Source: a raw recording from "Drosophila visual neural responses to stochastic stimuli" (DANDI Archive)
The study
The authors change ion channel expression in single cell types of the fly's motion-detection circuit and ask how the timing of inputs to the direction-selective T4 and T5 cells relates to the speed tuning of motion detection. T4 receives excitation from Mi1 and Tm3 and inhibition from Mi4 and CT1.

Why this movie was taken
It is one of many recordings collected to measure visual responses of individual cell types in control and manipulated flies; it was not chosen for what it shows and may be uneventful. A living female Drosophila carries RNAi against the calcium channel cacophony in Mi1, while Tm3 neurons in the optic lobe express GCaMP6f (brighter when calcium rises). Two-photon imaging, 930 nm excitation, one grey fluorescence panel. Visual stimuli were used in the session, but what was shown during this clip is not stored. Horizontal stripes or uniform flicker are probably stray stimulus light. The clip is an excerpt: 195 frames, 0 to 59.69 s, 4 raw frames averaged per frame, timed at the stated 13 Hz (a series header says 3 Hz, taken to be an error). Frames appear already motion-corrected, so jumps or black margins may remain. Light smoothing, fixed contrast, enlarged 2x; orientation and scale unknown; no bleaching correction.

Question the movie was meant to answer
How does Tm3 calcium fluorescence behave over time and across the field during a visual stimulation session in this fly?

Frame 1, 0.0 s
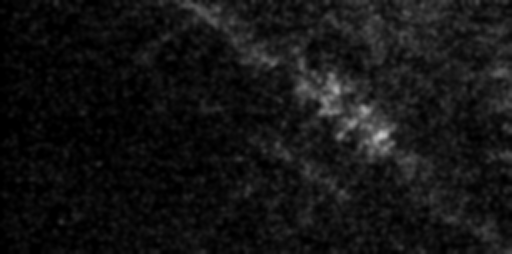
Tm3 neurons carry brightness-increase (ON) signals through the fly's medulla. Known from other work, each one takes input from lamina neurons, chiefly L1, in the outer medulla, then sends an axon through the deep layers, where it releases acetylcholine onto T4 dendrites, and on to the lobula. L1 releases less glutamate when light increases, relieving inhibition through the chloride channel GluClα, but GABA acting on Rdl receptors also helps produce the ON response, so it does not rest on the L1 synapse alone (PMC6845231). Tm3 then depolarizes and calcium enters through voltage-gated channels; GCaMP6f reports that rise, more slowly than the voltage itself. Mi1 runs in parallel as T4's other main ON excitor. Here Mi1, not Tm3, carries the cacophony knockdown, which should weaken Mi1's calcium entry and transmitter release. The recording therefore asks whether Tm3 still signals normally beside an impaired partner.

At this moment Tm3 arbors form an oblique band, as expected for processes stacked in one neuropil layer. A cluster of patches midway along it is brightest, probably terminals or branches of neighbouring columns, while the rest of the band and a fainter parallel strand, perhaps another Tm3 layer, barely rise above noise. Most arbors look to be near resting calcium, but one frame cannot separate activity in the bright patches from stronger expression or better focus; changes over time will.

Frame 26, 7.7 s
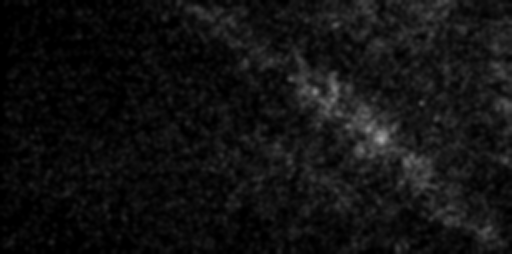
Tm3 calcium rises and falls locally, so the bright patches reflect changing activity and not only fixed expression. The mid-band cluster, bright at the start, dimmed by 1.2 s, stayed mostly weak until about 5.2 s, returned in the same place at 6.5 s and is now somewhat dimmer again. Decay within about a second fits calcium clearance and GCaMP6f unbinding once excitation stops.

Different columns peak at different times. Around 3.7 to 4.0 s a neighbouring stretch brightened while much of the cluster stayed dim, and now the patch just beyond the cluster has risen. A segment of the fainter parallel strand roughly doubled with the cluster at 6.5 s, supporting the idea that both layers hold arbors of the same Tm3 columns. Stray stimulus light was steady from about 0.3 s and began to fluctuate near 5.2 s, about a second before the cluster's return, so ON input, probably through L1, is a likelier cause than spontaneous activity. Tm3 therefore still produces calcium transients beside knocked-down Mi1; whether they are normal needs controls.

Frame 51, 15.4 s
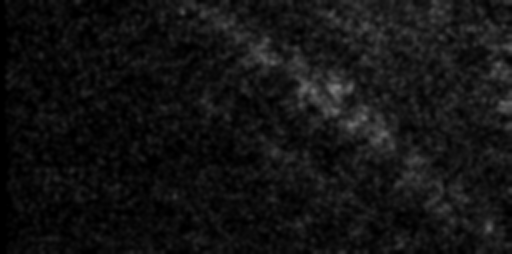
Neighbouring Tm3 columns went through a shared episode of raised calcium, fell quiet, and are now rising again. The dimming at 7.7 s was only a dip: the cluster reached a second peak at 8.3 to 8.6 s, with rises in the patch just beyond it and part of the fainter parallel strand, so columns that earlier peaked separately can also rise together. Calcium sagged by 10.2 s, jumped once more at 10.5 s, and was near its quiet level from about 12 to 15.1 s, although one end of the cluster was still modestly raised at 12.0 s. At 15.4 s the same patches brightened again, modestly, within one sampled step.

Recovery rules out bleaching as the cause of the dimming. Stray stimulus light points to the cause: it fluctuated from about 5.2 to 10.5 s, turned steady, and began to fluctuate again near 15.1 s. The main calcium rise followed the first change by about a second and the lasting fall came just after the light steadied, as expected if changing light gives these columns ON input, probably through L1, and opens their calcium channels. Two active spells are too few to establish a rhythm.

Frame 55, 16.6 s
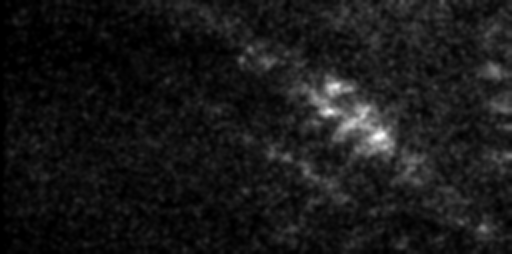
Tm3 columns in the mid-band cluster now fire a strong, shared calcium transient, the clearest since 8.3 s. The rise at 15.4 s was only a weak forerunner: it held until 15.7 s and had mostly faded by 16.0 s. Calcium then climbed more than threefold in about 0.6 s. The end of the cluster farther along the band led at 16.3 s, and the whole cluster was bright at 16.6 s, as was a segment of the parallel strand, again as expected if both layers belong to the same columns.

The band's opposite end barely changed and the arbor just before the cluster rose modestly, while the patch beyond about doubled, which argues against a uniform gain change. Stray stimulus light darkened at 15.7 to 16.0 s and was bright again by 16.6 s, as expected for an ON response; the light itself is far too weak to add this much signal. ON input, probably through L1, therefore likely opened calcium channels in these columns. GCaMP6f itself rises faster than this, so depolarization probably kept building or recruited further branches. The lead of one end could reflect a passing bright edge, but a single sampled step cannot show that.

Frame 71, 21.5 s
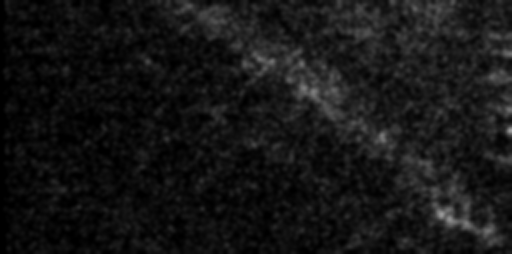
Tm3 columns in the mid-band cluster stay active for about four seconds before calcium falls and the remaining signal shifts along the band. The transient at 16.6 s, described as a single event, instead began a longer episode: calcium dipped by 17.5 s, was high again from 17.8 to 20.3 s, and dropped from 20.6 s to near its quiet level now. GCaMP6f decay alone would not rebuild the signal, so these columns were probably re-excited. In normal flies Tm3 answers a steady 5 s light step only transiently (PMC6845231), so repeated ON input from changing light fits better than constant brightness. Stray stimulus light did fluctuate until about 20.6 s and then steadied, as the calcium fell. The parallel strand faded with the cluster, again consistent with shared columns.

Other columns joined late. At 19.7 s the band's opposite end and a separate row of arbors away from the band brightened together, the patch just beyond the cluster peaked at 20.0 s, and arbors near the far end are now among the brightest. Rises at both ends of the band fit separate local inputs better than excitation sweeping one way.

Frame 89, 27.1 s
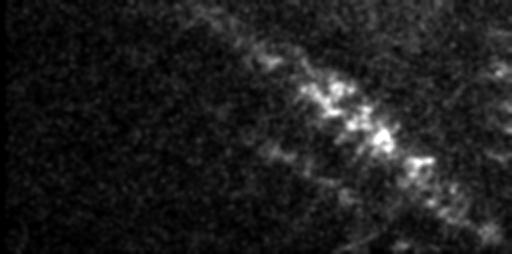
Tm3 columns along much of the band now reach the strongest and broadest calcium rise so far, after about four quiet seconds. The far-end activity seen at 21.5 s had largely faded by 23.4 s, when only a weak rise appeared at the opposite side of the cluster, and by 25.2 s all arbors were near their quiet level. The cluster rose in steps: slightly at 25.5 to 26.2 s, more strongly at 26.5 s, a dip at 26.8 s, then a doubling to 27.1 s. The patch beyond, the band's opposite end and the far end joined only at this last step, all within one sampled interval. This joint rise gives no support to my suggestion at 21.5 s of excitation travelling across columns.

Stray stimulus light stopped being steady near 25.5 s, so shared ON input, probably through L1, depolarizing many columns at once, explains this best. The bright spots are compact, probably boutons or fine branches where calcium entry is concentrated. A thin neurite and small patch also appear beside the strand, probably because their own calcium has risen. Tm3 can evidently still respond strongly beside knocked-down Mi1.

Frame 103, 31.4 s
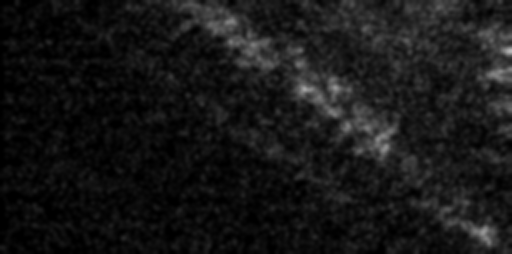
Tm3 columns in the mid-band cluster were excited repeatedly for about three and a half seconds, and their calcium is now falling toward its quiet level. The rise at 27.1 s was not the peak, as I implied: calcium climbed further by 28.6 s, dropped by about a third by 29.2 s, and was high again from 29.5 to 30.5 s. GCaMP6f can decay that fast once calcium entry stops, but the rebound needs fresh calcium entry, probably from renewed ON input through L1. The parallel strand, the thin neurite and a separate row of arbors all lost a third or more in the same dip while fine processes stayed distinct, so a brief fall in shared drive explains it better than lost focus.

Columns also diverged. The patch just beyond the cluster, active through 28.9 s, recovered only partly at 29.8 s, when the cluster and the band's opposite end were strong. This suggests that local drive changed between pulses. By 31.4 s the strand and neurite have faded with the cluster, just after stray stimulus light steadied near 30.8 s, although both ends of the band remain raised.

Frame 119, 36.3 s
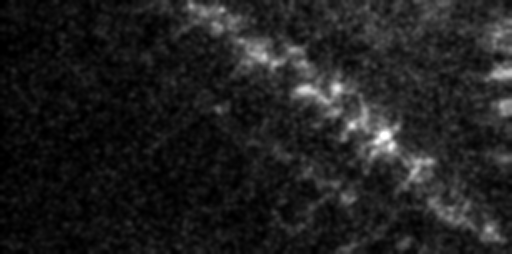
Tm3 arbors outside the mid-band cluster rise while the cluster is subdued, then calcium climbs along much of the band. The decline at 31.4 s was interrupted: at 32.3 s the cluster and segments of the parallel strand rebounded to a little under half their earlier peak, but the arbor just before the cluster was brightest. By 32.6 s the cluster had fallen, while the band's opposite end and a separate row of arbors away from the band stood high; the patch beyond rose at 32.9 s and again at 33.8 s. Stray stimulus light was steady throughout, so these may be late responses of columns with other receptive fields, or spontaneous activity.

The cluster then flickered at a modest level and reached its low at 35.7 s, when the stray light darkened. By 36.3 s its calcium has risen about two and a half fold, along with the flanks, and the brightest spot lies on a branched arbor, probably at boutons where calcium entry is concentrated. Renewed ON input through L1 remains the likeliest drive. The strand is dimmer but rises about threefold, so both layers respond in similar proportion.

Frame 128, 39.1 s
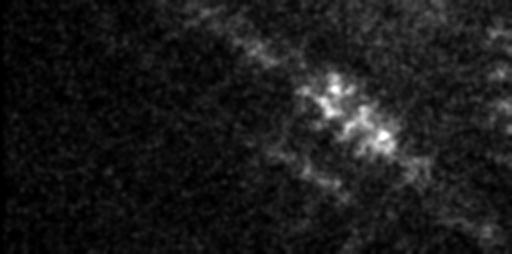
Tm3 columns in the mid-band cluster hold their calcium high for almost three seconds while their neighbours fall quiet, so a broad response narrows to a local one. The rise at 36.3 s was not yet the end point, as I implied: by 36.9 s calcium was higher in the cluster, the patch just beyond it and the far-end arbors, and the parallel strand had brightened too. The patch beyond then weakened from 37.2 s and was faint by 38.8 s, along with the far end, whereas the cluster dipped only slightly at 38.8 s and is bright again at 39.1 s.

GCaMP6f decay seen earlier took about a second or less, so the cluster probably still receives ON input through L1 that keeps its calcium channels opening, while drive to the flanks has stopped. Surround inhibition could sharpen this contrast. The fine neurites beside the strand have also disappeared, so a focus shift may exaggerate the flank fading, but the cluster's persistence argues against a uniform loss of signal.

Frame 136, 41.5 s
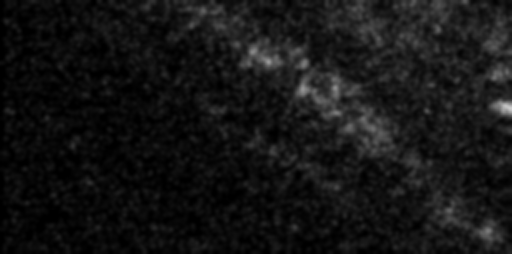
Tm3 columns in the mid-band cluster lose their raised calcium after one more brief recovery, while arbors on both sides stay modestly active. The cluster stayed high through 39.4 s, weakened by 40.0 to 40.3 s, was bright again at 40.6 s, then fell by 41.2 s to near its quiet level at 41.5 s. The parallel strand dipped, recovered and faded with it, again as expected for layers of shared columns. The closing fall, within about a second, fits calcium clearance and GCaMP6f unbinding once L1-driven input stops.

The rebound at 40.6 s probably includes renewed calcium entry, but the cluster looked softer at 40.3 s and fine neurites sharpened at 40.6 s, so focus may exaggerate it. The flanks had not stayed silent, as the last note implied: the band's opposite end and far-end arbors rose modestly by 40.6 s. Both remain visible at 41.5 s and now rival the cluster, so a uniform signal loss is unlikely and drive probably differs between columns.

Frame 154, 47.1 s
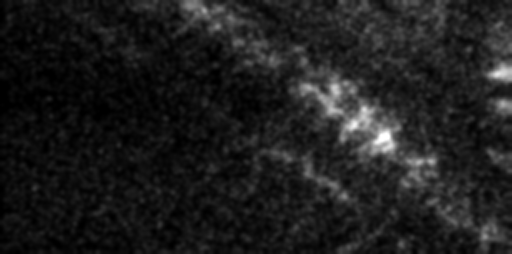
Tm3 columns in the mid-band cluster rest for about four seconds, then calcium rises strongly again. From 41.5 to 45.5 s most of the cluster stayed near its quiet level, but the half nearer the band's opposite end rebounded moderately at 41.8 to 42.2 s and near 43.1 s, and the other half rose weakly around 44.3 to 44.6 s. By 46.2 s both parts had risen; they fell back at 46.5 s, then climbed through 46.8 s. By 47.1 s calcium is higher still, most of all at the end nearest the patch beyond, which has risen too. A stepwise build-up is slower than GCaMP6f's own rise, so ON input, probably through L1, likely arrived in repeated pulses. Stray stimulus light began to fluctuate near 45.8 s, just before the first step.

The drive is not confined to the cluster: the band's opposite end and a separate row of arbors have also brightened markedly, while the far end rose only modestly and the arbor just before the cluster remains dimmer than at 41.5 s. The parallel strand and a thin neurite have brightened with the cluster, probably because calcium rises in these processes too. Such strong signals late in the recording suggest that neither bleaching nor adaptation has greatly reduced Tm3's response.

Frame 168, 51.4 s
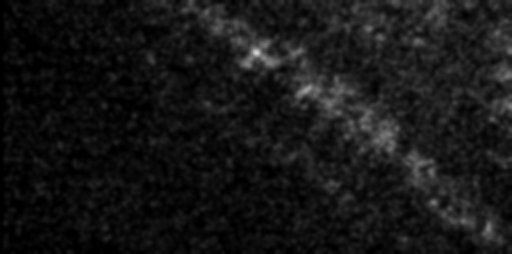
Tm3 columns in the mid-band cluster stay repeatedly active for almost four seconds, then lose most of their raised calcium within about 0.6 s. The rise at 47.1 s was only the start of this episode: the cluster dimmed at 47.7 s, peaked at 48.3 s, dipped at 48.9 s, recovered at 49.2 s, eased at 49.5 to 49.8 s and was bright from 50.2 to 50.8 s. Repeated ON input through L1 probably kept calcium channels opening. The flanks and the parallel strand dimmed too at 47.7 s, so part of these swings reflects drive shared across columns. The final fall came just as stray stimulus light became steady, near 50.8 s, as expected if that changing light supplied the drive.

Active columns also changed. Far-end arbors rose by 49.2 s and eased by 50.8 s, when the patch just beyond the cluster strengthened. At 51.1 to 51.4 s the arbor just before the cluster is high while the cluster and parallel strand fade. This contrast argues against a purely uniform signal loss and suggests that drive has ended in some columns while continuing in a neighbour; the order shows no consistent sweep along the band.

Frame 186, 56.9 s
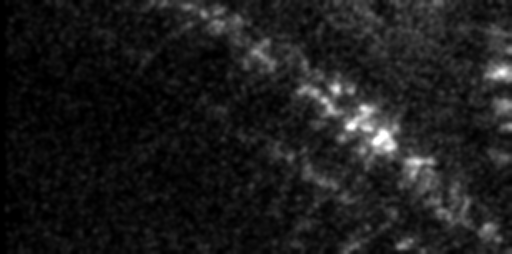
Tm3 columns rest for about four seconds, then calcium rises steeply along much of the band, one of the strongest and broadest responses so far. The arbor just before the cluster, where I suggested drive was continuing, had largely faded by 53.2 s, so its activity was brief, though it and the adjoining half of the cluster rose again modestly at 54.8 s. The rest of the cluster stayed low until a slight rise at 55.7 to 56.0 s, then climbed from 56.3 s. By 56.9 s it is very bright, the patch beyond and the opposite end have risen, and the parallel strand has risen in step. Stray stimulus light began to fluctuate near 55.4 s, so shared ON input, probably through L1 and opening calcium channels in many columns within a second, is the likeliest cause.

A separate row of patches away from the band, probably Tm3 arbors in another layer, had already brightened at 54.2 to 55.1 s while most of the cluster was quiet and the stray light steady, so these may belong to columns with different input. Thin neurites have reappeared, probably because their own calcium has risen. Tm3 still responds strongly near the recording's end, beside knocked-down Mi1.

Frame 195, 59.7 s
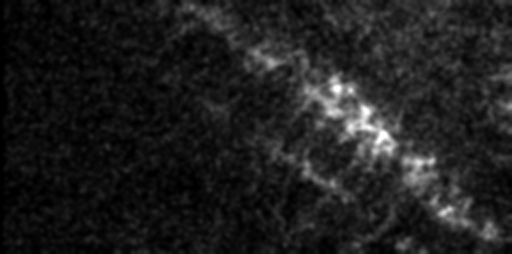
Tm3 columns in the mid-band cluster keep their calcium high to the end of the recording, while the response broadens. At 57.2 s the brightest activity sat at the end of the cluster nearest the patch beyond. All parts dipped at 58.2 s; by 58.5 to 58.8 s the cluster's other half, the arbor just before it, the opposite end and the patch beyond were high. Far-end arbors peaked at 59.1 s. By 59.7 s the cluster and opposite end are easing, while the patch beyond stays high and the far end holds slightly below its peak. This outlasts GCaMP6f decay, so ON input through L1 probably continues.

My early caution about rhythm can now be relaxed: episodes began near 6.5, 16.3, 26.5, 36.0, 46.8 and 56.3 s, each lasting about four to five seconds. This spacing of about 10 s, if the stated frame rate is right, matches stray stimulus light that fluctuated for about 5 s and was steady for about 5 s, so a repeated stimulus is far likelier than spontaneous activity. The first episode was about half as strong as those after 27 s, so Tm3 shows no rundown beside knocked-down Mi1, but only controls can show whether it responds normally.

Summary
Tm3 neurons carry ON signals through the medulla. From other work, light increments reduce L1's glutamate release, and relief of inhibition together with GABA-dependent steps (PMC6845231) lets Tm3 depolarize, take in calcium and release acetylcholine onto T4. Here GCaMP6f reports that calcium, while Mi1, a parallel T4 input, carries the cacophony knockdown.

A mid-band cluster of Tm3 arbors was active at 0 s, dimmed by 1.2 s, and then went through six episodes beginning near 6.5, 16.3, 26.5, 36.0, 46.8 and 56.3 s. Each completed one lasted about four to five seconds, with dips and rebounds that probably reflect renewed ON input, and was followed by about five quieter seconds. The first episode was weak; those after 27 s were about twice as strong. Neighbouring columns sometimes joined, as at 27.1 and 36.3 s, then weakened while the cluster stayed active, as at 39.1 s. A fainter parallel strand, probably another layer of the same columns, followed the cluster closely and in similar proportion. At 59.7 s calcium was still high in the cluster and the patch beyond it, with the far end just past its peak.

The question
The movie answers this largely. Tm3 calcium cycles between active and quiet phases about every 10 s; cluster signal is about two to three times higher in active phases. Activity is uneven across the field: mostly local at 16.6 s, broad at 27.1 and 36.3 s. No consistent sweep or rundown appeared. Stray stimulus light alternates on the same cycle, steady for about 5 s and fluctuating for about 5 s. Calcium rises within about a second after it begins to fluctuate and falls soon after it steadies, so these episodes are very probably visual responses, although what was shown is not stored. A control fly also cycles about every 10 s, with swings of similar relative size. Two other Mi1-knockdown flies, over a shared stretch of session, show closely matching fluctuations (r about 0.8), as stimulus drive would produce. One fly per condition, perhaps seeing different stimuli, cannot show whether Mi1 knockdown alters Tm3. Arbors keep the same pattern and texture in active and quiet phases, so focus is unlikely to cause the episodes, though brief blur may affect single moments.

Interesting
1. Dips and rebounds within episodes often involve many arbors at once (29.2, 47.7 and 58.2 s). Tm3 answers a steady 5 s light step only transiently in normal flies (PMC6845231), so several seconds of high calcium suggests repeated ON transients to changing light. Brief tissue movement could add to the dips. Fairly sure of stimulus locking of the episodes, less of each pulse; intervals depend on the stated frame rate. Test by aligning calcium with the stimulus record and repeating in darkness.

2. Columns changed partners: flanks weakened while the cluster persisted (36.9 to 39.1 s), and the opposite end and a separate row of arbors rose while the cluster fell and stray light was steady (32.3 to 32.9 s). Different receptive fields, surround inhibition or delayed responses could explain this. Fairly sure of the differences. Test by mapping receptive fields with white noise and varying stimulus size.

3. Episodes roughly doubled in strength between 6.5 and 27 s, then levelled off. A rise in behavioural state, a change in stimulus, or slow drift of the imaging plane could explain it. Sure of the growth, unsure of its cause. Test with identical repeats, recorded walking and a calcium-insensitive red marker, in control and knockdown flies.

